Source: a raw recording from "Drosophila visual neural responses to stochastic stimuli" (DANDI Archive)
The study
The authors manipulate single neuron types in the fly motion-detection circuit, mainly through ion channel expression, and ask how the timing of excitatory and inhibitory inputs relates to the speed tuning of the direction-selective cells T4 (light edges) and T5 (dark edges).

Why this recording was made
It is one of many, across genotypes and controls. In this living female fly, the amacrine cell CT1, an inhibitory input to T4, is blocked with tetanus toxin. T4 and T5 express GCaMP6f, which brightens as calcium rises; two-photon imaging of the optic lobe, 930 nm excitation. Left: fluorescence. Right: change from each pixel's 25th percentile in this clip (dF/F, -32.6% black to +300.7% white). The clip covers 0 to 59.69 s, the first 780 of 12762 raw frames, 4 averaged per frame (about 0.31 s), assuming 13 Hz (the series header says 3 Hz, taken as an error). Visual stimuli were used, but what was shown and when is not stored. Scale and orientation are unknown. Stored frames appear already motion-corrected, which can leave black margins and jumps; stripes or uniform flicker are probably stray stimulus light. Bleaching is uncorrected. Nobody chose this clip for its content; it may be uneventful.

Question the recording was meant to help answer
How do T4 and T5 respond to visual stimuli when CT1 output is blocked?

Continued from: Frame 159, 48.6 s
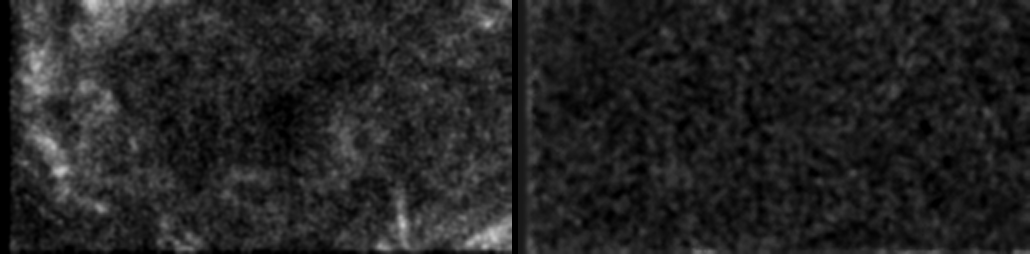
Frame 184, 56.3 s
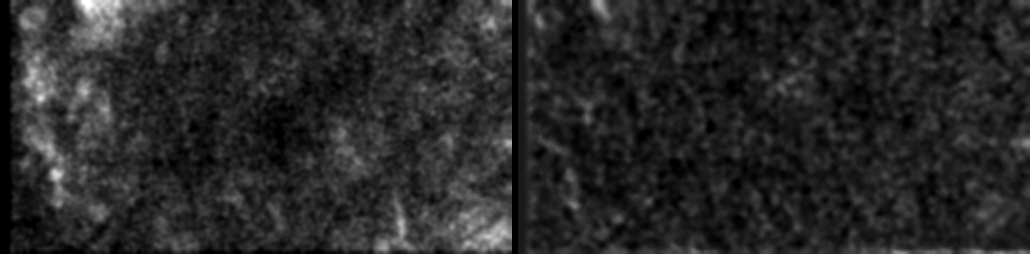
The T4/T5 population stays near rest for most of this interval, broken by a few short, modest pulses and nothing like the strong bursts near 30 s. Neuropil beyond the dark zone, near the field edge, nearly doubles its signal at 49.5 s and fades over the next 0.6 s. Calcium then shows no clear local rise at 51.1 s.

The clearest event comes at 52.6 s, when several short processes and spots on the side away from the outer band double their signal together; they remain high at 52.9 s and drop to near rest at 53.2 s. Joint onset suggests shared excitation. The tissue margin jumps at 52.6 s as well, so movement into focus may contribute, but the processes dim while the margin stays put, which favours a calcium pulse.

A small patch in the outer band is faintly raised at 52.3 and 53.8 s. A hazy patch above the dark zone rises at 54.8 to 55.1 s, perhaps from weak or poorly synchronised input, and is faint afterwards; the tissue jumps then too, so focus drift could look similar. Thin lines and spots in the outer band at 55.1 and 56.3 s change shape as the tissue shifts, so displacement probably explains much of their signal. Without CT1 output, the neurites thus again hold low calcium for seconds, though their stimulus remains unknown.

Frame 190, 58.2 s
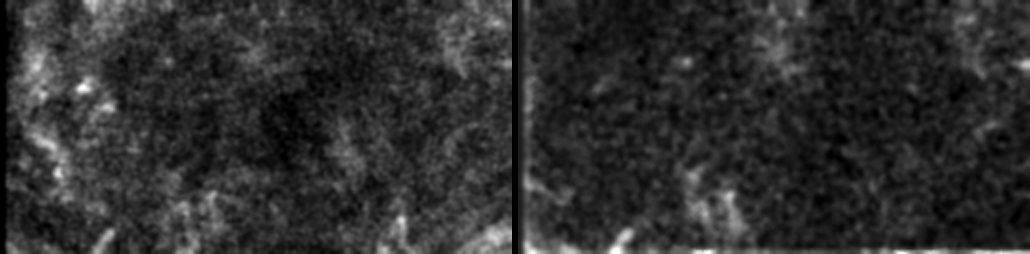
T4/T5 neurites become active again after a brief rest, first in one cluster and then at separate sites. The weak haze of 56.3 s is gone by 56.6 s, when a patch at the far field edge brightens for a single averaged frame, too briefly to tell calcium entry from displacement.

From 57.2 s a cluster of several short processes builds through 57.5 s to a high at 57.8 s and largely holds at 58.2 s, only its compact spot weakening. It occupies the place of the branching neurite that flashed at 34.2 s, so the same cells may be recruited again. This rise over about 0.6 s is slower than in the first burst, suggesting sustained or summing depolarisation, or neighbouring cells joining. Its processes keep their places and brighten in raw fluorescence too, favouring calcium entry, though slow focus drift is possible.

By 58.2 s two hazy patches elsewhere have risen, one near the earlier haze, so shared drive is plausible. The paired bouton-like swellings in the outer band, bright at rest, gain about 35 to 50% together, as at 33.2 s, through weak calcium entry or focus. A curved process at the field edge changes shape, so movement probably contributes there. Without CT1 output, quiet neurites remain readily excitable.

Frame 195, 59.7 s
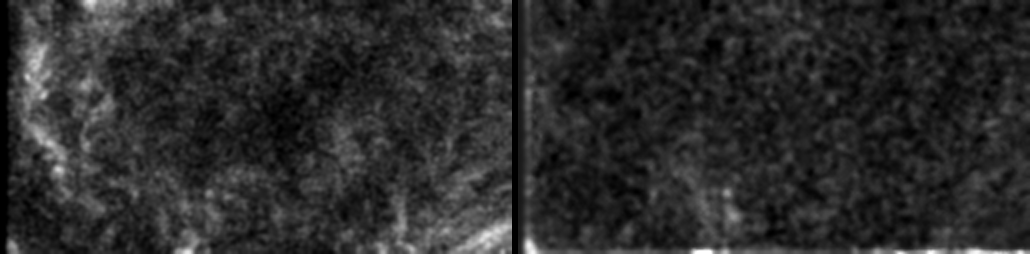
The T4/T5 cluster holds its calcium for over a second more, then declines as the clip ends. Raised from 57.2 to 59.4 s, it is among the most sustained local events here, so excitation probably continued or repeated; GCaMP6f decay alone would not hold the signal this long. The strongest site changes within it: a straight process lights up along its length at 58.8 s, then signal concentrates in a swelling at 59.1 to 59.4 s. Neighbouring cells may be joining in, but shifting focus could also redistribute the signal.

The hazy patches elsewhere fade sooner, mostly by 59.1 s, so any shared drive did not last equally at every site. By 59.7 s the straight process and swelling are nearly lost, while two spots on the adjacent branch persist weakly. The loss within one averaged frame, as neuropil texture changes, suggests that focus sharpened a real decline. Without CT1 output, prolonged activity can still end, but this clip alone cannot test speed or direction tuning.

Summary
T4 and T5 compute the direction of moving light and dark edges by combining excitation with offset inhibition. In other work, CT1 is a wide GABAergic cell with one terminal per column in both medulla and lobula, contacting T4 and, with more synapses, T5 (PMC5435463, PMC6338461); here tetanus toxin should silence it. GCaMP6f reports the resulting calcium, probably entering mainly through voltage-gated channels.

The T4/T5 neurites alternated between near-rest and short, local activity. The first burst (0.6 to 1.5 s) was the widest at any one moment, with a branched cluster near the top of the scale, and was nearly over by 2.2 s. Single small groups followed: a spot (7.7 s), an elongated process (9.8 s), a forked neurite (12.6 to 12.9 s) and a strip (17.8 to 18.8 s, peak 18.5 s). The longest episode came from 28.0 to 32.6 s, when separated groups rose together or in turn, with a partial lull near 29.8 s. Short pulses at separate sites continued at 33.5 to 34.8 s. The mostly quiet remainder was broken by the strip again (43.7 to 44.0 s), an edge patch then a hooked neurite (45.5 to 46.8 s), weaker pulses (49.5, 52.6 s) and a cluster active from 57.2 to 59.4 s and fading at 59.7 s. Tissue movement and focus shifts probably shaped several signals, notably at 29.2 s and along the outer band's edges.

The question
This movie answers the question only partly, and only at the most basic level. With CT1 blocked, T4/T5 neurites can still raise calcium strongly (0.6, 12.6, 30.5 s), remain locally restricted (12.6, 18.5 s) and return towards rest (2.2, 19.4, 32.0 to 33.2, 40.9 s). Silencing CT1 therefore did not produce continuous, widespread activity here. A clip from a fly labelled as an unmanipulated Mi1-driver control also alternates local bursts with near-rest, so this pattern cannot be credited to the loss of CT1.

Whether these events are visual responses is unknown, because stimulus content and timing are missing. The clip cannot show direction selectivity, speed tuning or a CT1-specific effect: no matched control with the same stimulus and imaging plane is available, T4 and T5 are labelled together, and dF/F hides any change in resting calcium. The handovers at 30.5 to 31.1 s and 45.8 to 46.2 s do not establish a direction.

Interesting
1. One small locus beside the dark zone is recruited repeatedly: a spot (7.7 s), the fork (12.6 s), the strip (18.5 s), the arc (31.4 s) and the strip again (43.7 s). The branching neurite of 34.2 s also returns within the cluster of 57 to 59 s. This suggests fixed groups of neurites with shared input, perhaps one or a few retinotopic columns. Confidence is moderate that the place is the same, low that the same cells fire. Sparse labelling of single T4 or T5 cells with repeated, logged stimuli would test it.

2. Separated sites rise nearly together (28.3 to 28.6 s and 30.2 to 30.5 s), then an arc rises as a compact spot declines (31.1 s). This could reflect shared visual drive passing across retinotopic columns, or coordinated spontaneous activity. Confidence is moderate that some calcium changes are real, low about their cause. Recording in darkness, then with moving edges and logged stimulus times, would separate these.

3. Event duration varies: the strip lasts little more than 1 s, the last cluster over 2 s, and the curved neurite stays raised from about 10.2 to 16.0 s. Longer events could mean repeated excitation or weaker inhibition without CT1, although slow displacement could prolong the curved neurite's signal. Confidence is low that CT1 is involved. Comparing durations for identical stimuli in toxin and inactive-toxin flies, with voltage imaging, would test it.

